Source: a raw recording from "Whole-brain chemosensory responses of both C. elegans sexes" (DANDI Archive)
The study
Adult C. elegans hermaphrodites and males (NeuroPAL strain with GCaMP6s in all neuronal nuclei) were held in a U-shaped microfluidic trap while food, pheromone, odour, salt, osmotic and toxic cues were flowed past the nose in random order, each for 15 s followed by 45 s of buffer. The collection was made to compare chemosensory responses across the brain between the sexes.

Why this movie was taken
It is one recording of many, showing one adult male (20221014_m6) at its first presentation of 800 mM sorbitol (osmotic stress), delivered 15.4 to 30.5 s, with buffer before and after. Left panel: whole field, head on the right (nose up), tail on the left, mid-body out of view; green is GCaMP6s (brighter means more calcium), magenta a calcium-insensitive red marker of neuronal nuclei. Right panel: the same head enlarged 2x, GCaMP6s alone in gray. Small specks along the body can be gut autofluorescence. Spinning-disk volumes of 23 planes, smoothed and maximum-projected, so nuclei at different depths can overlap. 160 frames, 0 to 59.77 s (about 0.38 s apart); 0.4 µm per pixel in the left panel. Contrast is fixed; motion and bleaching are uncorrected. The recording was not chosen for its content and may be uneventful.

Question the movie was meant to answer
Does calcium in head or tail neuronal nuclei change around the sorbitol delivery, and if so where, when and in which direction?

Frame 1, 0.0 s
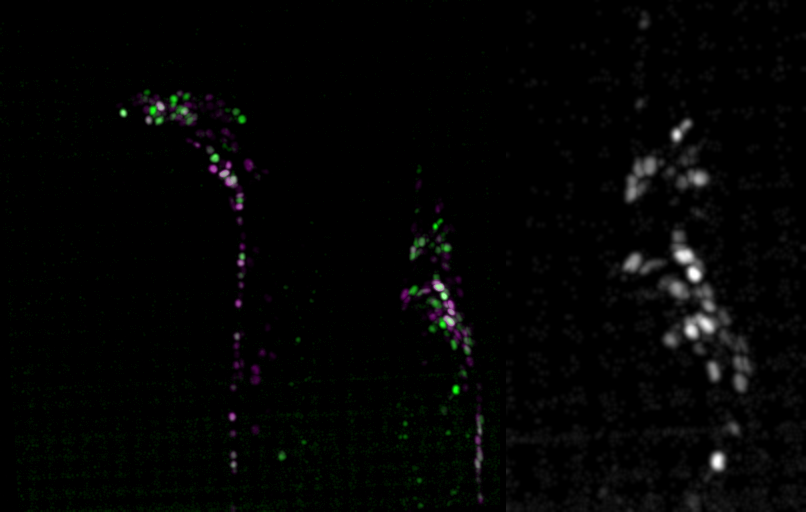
This adult male's nervous system appears as neuronal nuclei. In the head, an anterior group is separated by a nucleus-poor gap, probably where the nerve ring's synaptic neuropil lies, from the denser lateral and ventral ganglia behind it. Nuclei trailing backward belong to the retrovesicular ganglion and ventral cord, whose motor neurons also form the single-file chain leading into the tail. The crowded tail cluster fits the male's enlarged posterior ganglia, which include many sex-specific mating neurons.

Sorbitol will test osmotic avoidance. From other work, ciliated ASH neurons in the amphids detect high osmolarity through TRPV channels (OSM-9/OCR-2), depolarise, and excite the command interneurons, including AVA, that drive reversal. Calcium entering an active neuron reaches its nucleus, where GCaMP6s reports it with some lag and smoothing.

The worm is now in buffer, about 15 s before delivery. The network is not silent-looking: several nuclei in the lateral and ventral ganglia, a few at the front of the anterior group and many in the tail have strong GCaMP signal, while neighbours show mainly the red marker. A single frame cannot separate ongoing activity from differences in expression or depth, so this is the baseline for each nucleus. I cannot assign ASH or AVA by position alone.

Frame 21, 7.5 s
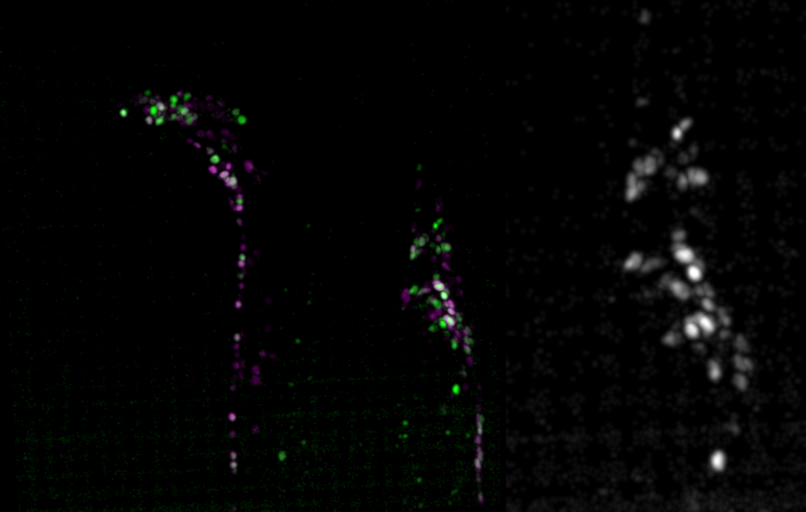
The male's nervous system holds steady in buffer: through the first 7.5 s, no head or tail nucleus shows a GCaMP6s rise or fall larger than the flicker between neighbouring volumes. The same nuclei in the lateral and ventral ganglia, at the front of the anterior group and in the tail stay bright, and the fainter ones stay faint.

This weakens the idea that the bright nuclei were caught during brief calcium transients, which would have begun to decay over several seconds. They more probably reflect lasting differences in reporter expression or depth, or sustained tonic calcium, which steady signal cannot separate. In other whole-brain recordings, immobilised worms switch spontaneously between command states, with AVA and its partners rising or falling together; no such coordinated switch is visible here. The nuclei also barely shift, so a clear change after delivery at 15.4 s would be hard to blame on movement.

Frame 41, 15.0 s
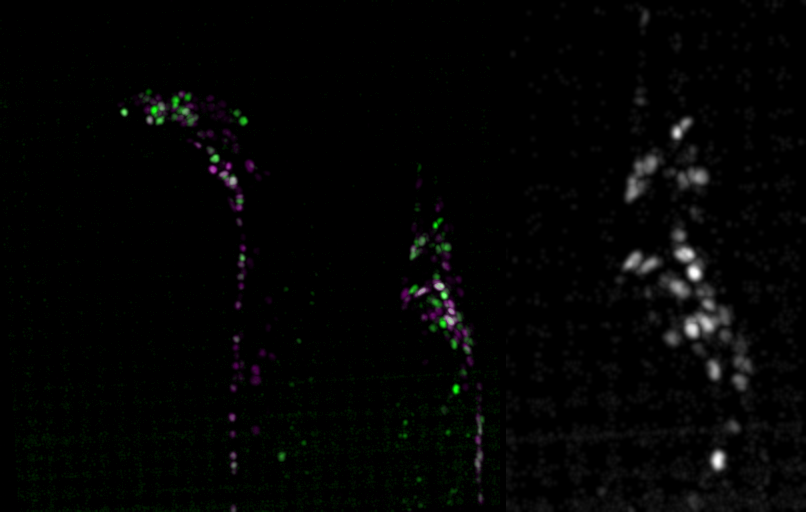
The male's nervous system begins a coordinated change of state while still in buffer, so it starts spontaneously and not as a sorbitol response. The inner of two probably dorsal neurons just behind the nerve-ring gap starts first, from about 10 s, and doubles its signal by 15.0 s, while its outer neighbour stays level. From about 12 to 13 s the bright neuron at the front of the ganglion and the outer of the bright pair at its rear fall steadily, each losing about a fifth to a quarter by 15.0 s. That is too fast for bleaching, because the bright cell beside each one barely changes or changes much less.

The change reaches the tail. In the motor-neuron chain leading into it, at least four nuclei lose roughly 40 to 60% over the same seconds, and two others begin to rise. Opposite changes in interleaved cord neurons suggest that two motor pools are exchanging activity. In other work, A- and B-type motor neurons are more active in backward and forward movement, and the interneurons above them switch state stochastically (PMC6173582). The cells and the direction are not identified here.

The marker described as calcium-insensitive changes in the same nuclei, often more strongly, so the two labels may be mixed or exchanged. Steady neighbours make tissue movement an unlikely cause.

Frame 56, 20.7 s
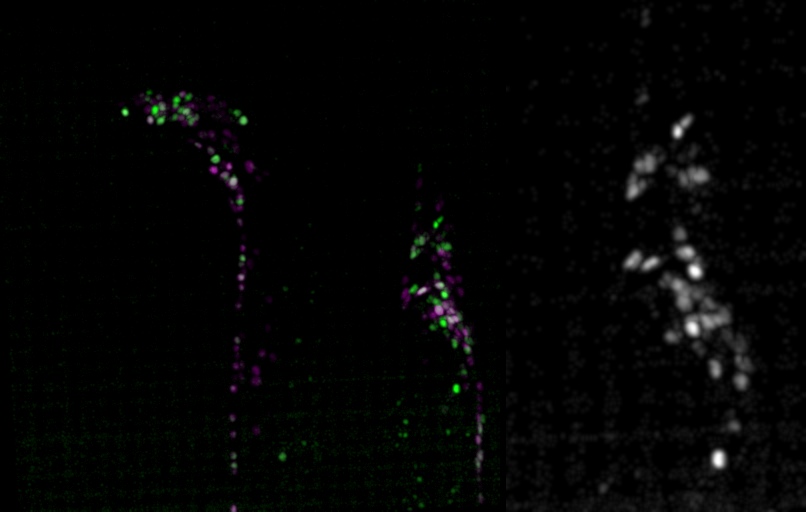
The change of state that began in buffer carries on through sorbitol arrival, and one further neuron switches on inside it. This lateral-ganglion cell, behind the dorsal pair, is silent until about 17 s, appears by 18.0 s and keeps climbing to 20.7 s, more than tenfold above its start. A lag of roughly 2 s after delivery would suit fluid exchange at the nose and the slow rise of nuclear GCaMP6s, so it is the best candidate for an osmotic response, in an amphid sensory neuron or an interneuron it drives. It could equally be a late member of the sequence already under way, and position alone cannot identify it. A second riser, beside the rear pair, had already begun at about 14 s.

The front and outer rear neurons keep falling, to nearly half their starting signal, with no sharp break at delivery. The dorsal neuron stays high. One neuron of the anterior group has lost about a third of its signal.

In the tail, the motor neurons that were falling drop to about a third or less of baseline, while two risers in the same chain reach two- to threefold. The pattern now spans head, cord and tail, as expected of a network-wide motor-state switch, though sorbitol may have strengthened it.

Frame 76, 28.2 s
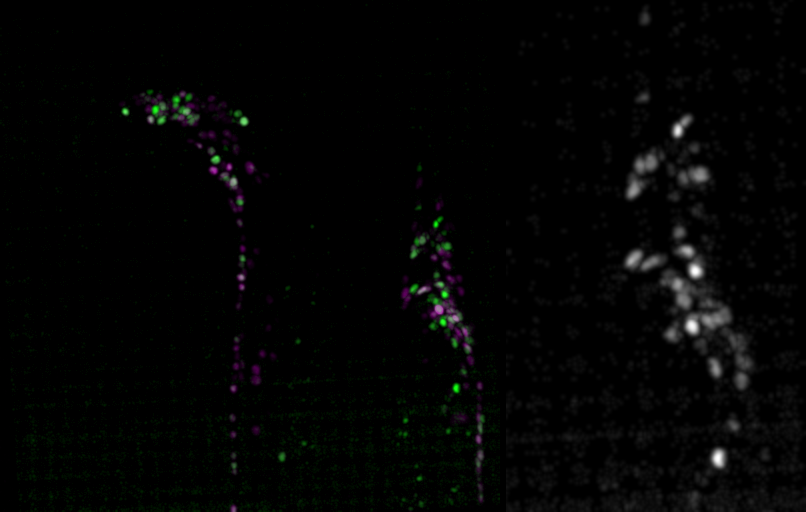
The switched network state holds through most of the delivery. The front and outer rear neurons of the ganglion stay low, at roughly half their starting signal or less, with the rear one still sinking. In the ventral cord leading into the tail, the silenced motor neurons stay at a third or less of baseline while their risen neighbours stay raised. Opposed groups held apart for many seconds fit mutual inhibition between forward and backward command circuits, which other work describes (PMC6173582), but this movie does not show which state the worm has entered.

The lateral-ganglion neuron that rose after delivery peaks at about 24 s and is slightly lower by 28.2 s. A plateau with a mild sag would suit a sensory neuron still being driven while partly adapting, but a cell following the network state would look the same, and bleaching may add to the sag. Removal of sorbitol at 30.5 s is the better test.

The inner dorsal neuron leaves the others. Its calcium stays high until about 23 to 24 s, then declines to well below its outer neighbour by 27 to 28 s, with sorbitol still present. Having risen first, before delivery, it also falls first, so it seems to belong to an early phase of the switch. The neighbour's steadiness argues against tissue tilt.

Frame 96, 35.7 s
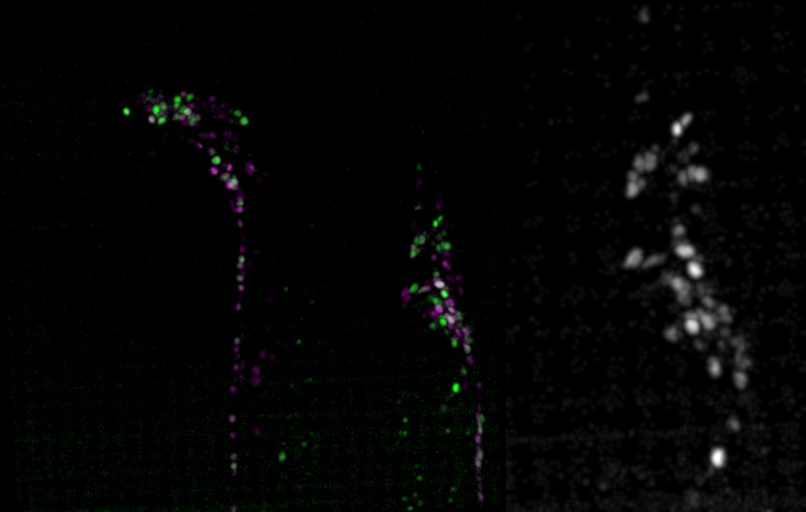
The network starts to swing back shortly after sorbitol gives way to buffer at 30.5 s. The front neuron of the ganglion and the outer one of the rear pair change little through 33.1 s, then climb, the front one clearly by 34.6 s and the rear one by 35.7 s. These are the two cells that fell from 12 to 13 s onward, so they are recovering earlier activity and need not be giving an off-response. In the cord leading into the tail, several silenced motor neurons also begin to rise at about 34 to 36 s, and the ones that had risen fall back. The riser beside the rear pair drops sharply between 31 and 34 s.

The 3 s delay would allow sorbitol removal to trigger the return, by sensory off-signalling or lost drive. Because the first switch began without a cue, a spontaneous end to the state is just as possible.

The lateral-ganglion neuron that rose during sorbitol fades steadily, with no visible break at removal. Loss of drive would explain this, but the fall extends its earlier sag, so adaptation, bleaching or the returning network state remain possible. The inner dorsal neuron is low. Neighbours changing in opposite directions argue against focus drift.

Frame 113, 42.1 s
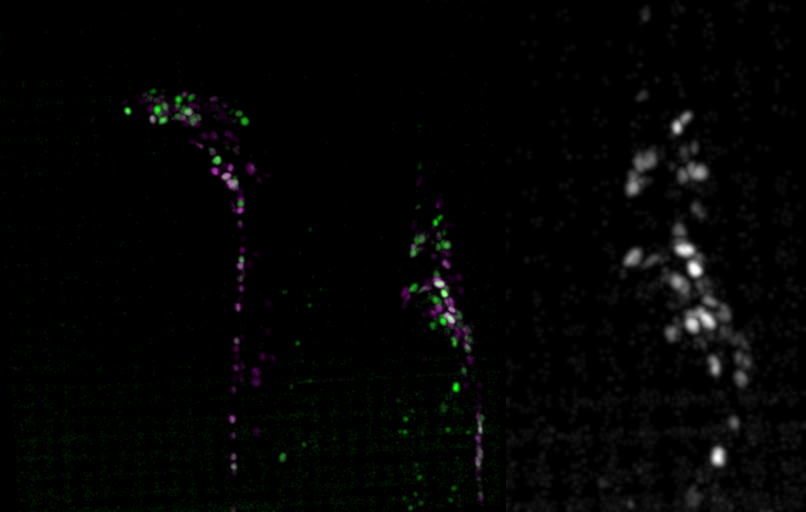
The neurons that had been silenced regain most of their earlier activity, so the network is returning to the state it held at the start. The front neuron of the ganglion climbs until about 40 s and then levels off. The outer neuron of the rear pair rises more slowly and reaches its plateau by about 42 s, again nearly level with its bright neighbour. Both recover to roughly 90% of their starting signal. This makes recovery a better description than a new off-response, and the different speeds suggest that each cell also has its own synaptic or intrinsic currents.

The motor neurons in the tail chain follow the same course. Those that fell climb back to about 70 to 90% of baseline by 42.1 s, and those that rose are back near their starting level. Head, cord and tail therefore reverse together over about 8 s, as expected if shared command interneurons set the state.

The lateral-ganglion neuron that rose during sorbitol fades nearly to silence. Both lost osmotic drive and the network's return could explain this. The inner dorsal neuron remains low.

A faint nucleus in the nerve-ring gap brightens from about 40 s. It follows the return and does not fit the earlier pattern, so a direct link to sorbitol removal is doubtful.

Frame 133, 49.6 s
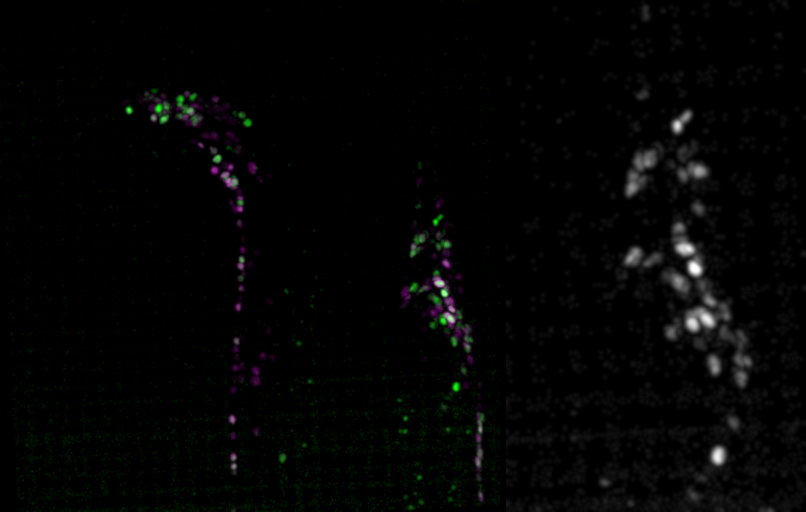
The network holds a plateau close to the one it held in the first buffer period, about 19 s after sorbitol left. The front neuron of the ganglion and the outer neuron of the rear pair stay raised, at about 85 to 90% of their starting signal, and bleaching could account for much of the shortfall. In the tail chain, the recovered motor neurons stay bright and the opposed ones stay near baseline. A stable, worm-wide pattern lasting this long fits a maintained motor state better than a sensory rebound, although prolonged signalling from the removal could help to hold it.

The lateral-ganglion neuron that rose during sorbitol is back at its silent level, with no second rise now that the osmotic cue is gone. The inner dorsal neuron stays low.

The faint neuron in the nerve-ring gap is the exception: it keeps brightening slowly, from the low level it held until about 40 s to nearly twice that by 49.6 s. A slow ramp within a steady state could reflect a cell that tracks how long the state has lasted, as some forward-active neurons do in moving worms (PMC13246447), but its identity is unknown and overlap with deeper nuclei could contribute.

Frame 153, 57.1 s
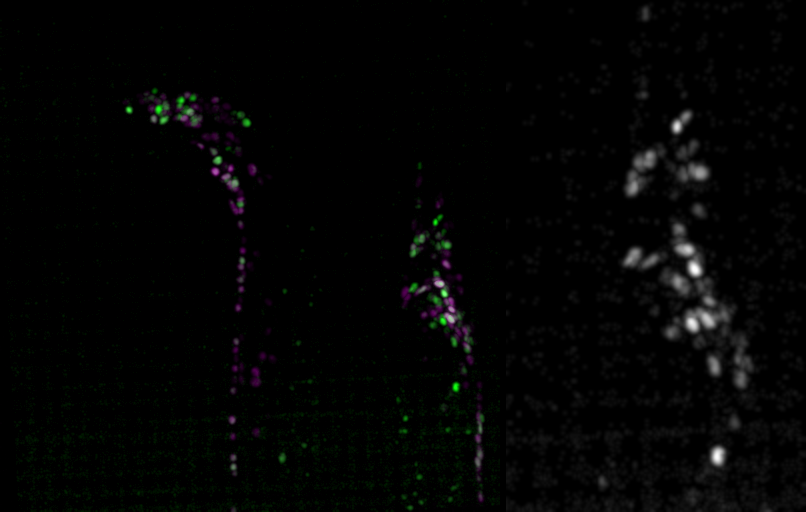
The network begins a second change of state in plain buffer, with the same cells moving in the same directions as before delivery. The inner dorsal neuron again leads in the rise, climbing from about 54.5 s while its outer neighbour changes little. The front neuron of the ganglion falls from about 54 s and the outer rear neuron from about 52 s, each losing about a fifth by 57.1 s, far more than bleaching took from them over the preceding plateau.

The tail joins in. Motor neurons in its chain that fell around delivery are falling again from about 55 s. The opposed ones are only starting to rise by 57 s, more clearly in the second marker than in GCaMP6s. The order resembles the first episode, in which the dorsal neuron led and the risers in the cord followed.

No cue has been present for over 20 s. This is strong support for a spontaneous, recurring switch, with onsets about 42 s apart, and it weakens any claim that sorbitol caused the first one. In other restrained worms, command and motor neurons also form opposed, long-lasting groups only weakly tied to stimulus onset (PMC13661047).

The lateral-ganglion neuron that rose during sorbitol stays silent, but in the first episode it joined about 5 s after the others began, so this is not yet a fair test.

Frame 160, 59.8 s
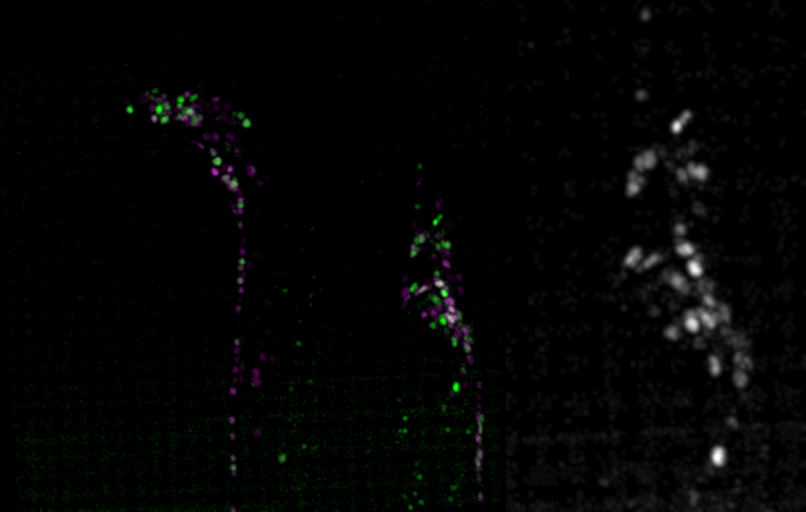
The second change of state deepens through these last 2.7 s, about 29 s after sorbitol removal. The outer rear neuron of the ganglion loses a further fifth or so and the front one a little less, so both now sit near 60 to 70% of their plateau. The inner dorsal neuron climbs slightly more, still below its outer neighbour. In the tail chain, motor neurons that fell in the first episode keep falling, and the opposed ones keep rising. The neuron in the nerve-ring gap, which had ramped up over the restored state, fades to about half as that state ends. The record stops before the lateral-ganglion neuron could be expected to join, so whether it fires without sorbitol remains open.

Over the whole trial, head, cord and tail neurons changed together twice. The first episode began about 12 to 13 s, before delivery, and reversed from about 33 s, shortly after removal. The second began in buffer at about 54 s. One lateral-ganglion neuron rose about 2 s after delivery and sank gradually. This suggests a spontaneous, network-wide switch of motor state that overlapped the sorbitol pulse, with at most one clear candidate for an osmotic response. The cells remain unidentified.

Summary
The male's amphid neurons sample fluid at the nose and pass signals through nerve-ring synapses to interneurons and motor neurons; nuclear GCaMP6s reports the resulting calcium with some lag. The main event is a coordinated change of state across head, ventral cord and tail. A probably dorsal neuron rose from about 10 s. From 12 to 13 s a front and a rear ganglion neuron fell, finally to about half or less, and motor neurons in the chain leading into the tail fell to a third or less while others among them doubled or tripled.

Sorbitol arrived at 15.4 s, after this had begun. One lateral-ganglion neuron then rose from about 17.5 s, peaked near 24 s and sank gradually. After removal at 30.5 s the state reversed from about 33 s, and most cells regained 70 to 90% of their starting signal by 42 s. A second change in the same directions began in buffer at about 54 s and was still deepening at the end.

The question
Yes, calcium-reporter signal changed around the delivery, in head and tail, in both directions. In the head, the front and rear neurons decreased (12 to 30 s) and recovered (33 to 42 s), while the dorsal neuron and a cell beside the rear pair increased before delivery. In the tail chain, at least four nuclei decreased and two or more increased over the same period, then reversed.

Most of this cannot be credited to sorbitol: it started 2 to 3 s too early and recurred without a cue. The lateral-ganglion neuron has the right timing for an osmotic response, but it may be a late member of the same sequence. The reversal about 3 s after removal could be cue-driven or coincidental.

The marker described as calcium-insensitive changed in the same nuclei, usually by more, here and in two other worms of the collection. The labels may be mixed or exchanged, so the marker cannot serve as a reference. The timing is similar in both, and neighbours changing in opposite directions make movement an unlikely cause. One presentation, bleaching, overlapping nuclei and unidentified cells limit the rest.

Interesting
1. The worm appears to switch motor state spontaneously, with onsets about 42 s apart and a similar order of cells. Opposed cord neurons fit A- and B-type motor neurons under mutually inhibiting command interneurons (PMC6173582). Confidence is high for the coordinated change, moderate for a motor-state switch and low for its direction. NeuroPAL identification of AVA, AVB and cord motor neurons would test it.

2. The lateral-ganglion neuron rose more than tenfold about 2 s after delivery. Confidence is high for the rise and low to moderate for an osmotic cause. It should rise at every sorbitol pulse and stay silent during spontaneous switches if it is sensory; repeated trials and *osm-9* mutants would test this.

3. The state reversed soon after sorbitol left. Sensory changes may bias when a spontaneous state ends without starting it. Other restrained worms show command and motor groups only weakly tied to stimulus onset (PMC13661047). Confidence is low from one trial; comparing switch times across many pulses and buffer-only periods would decide.

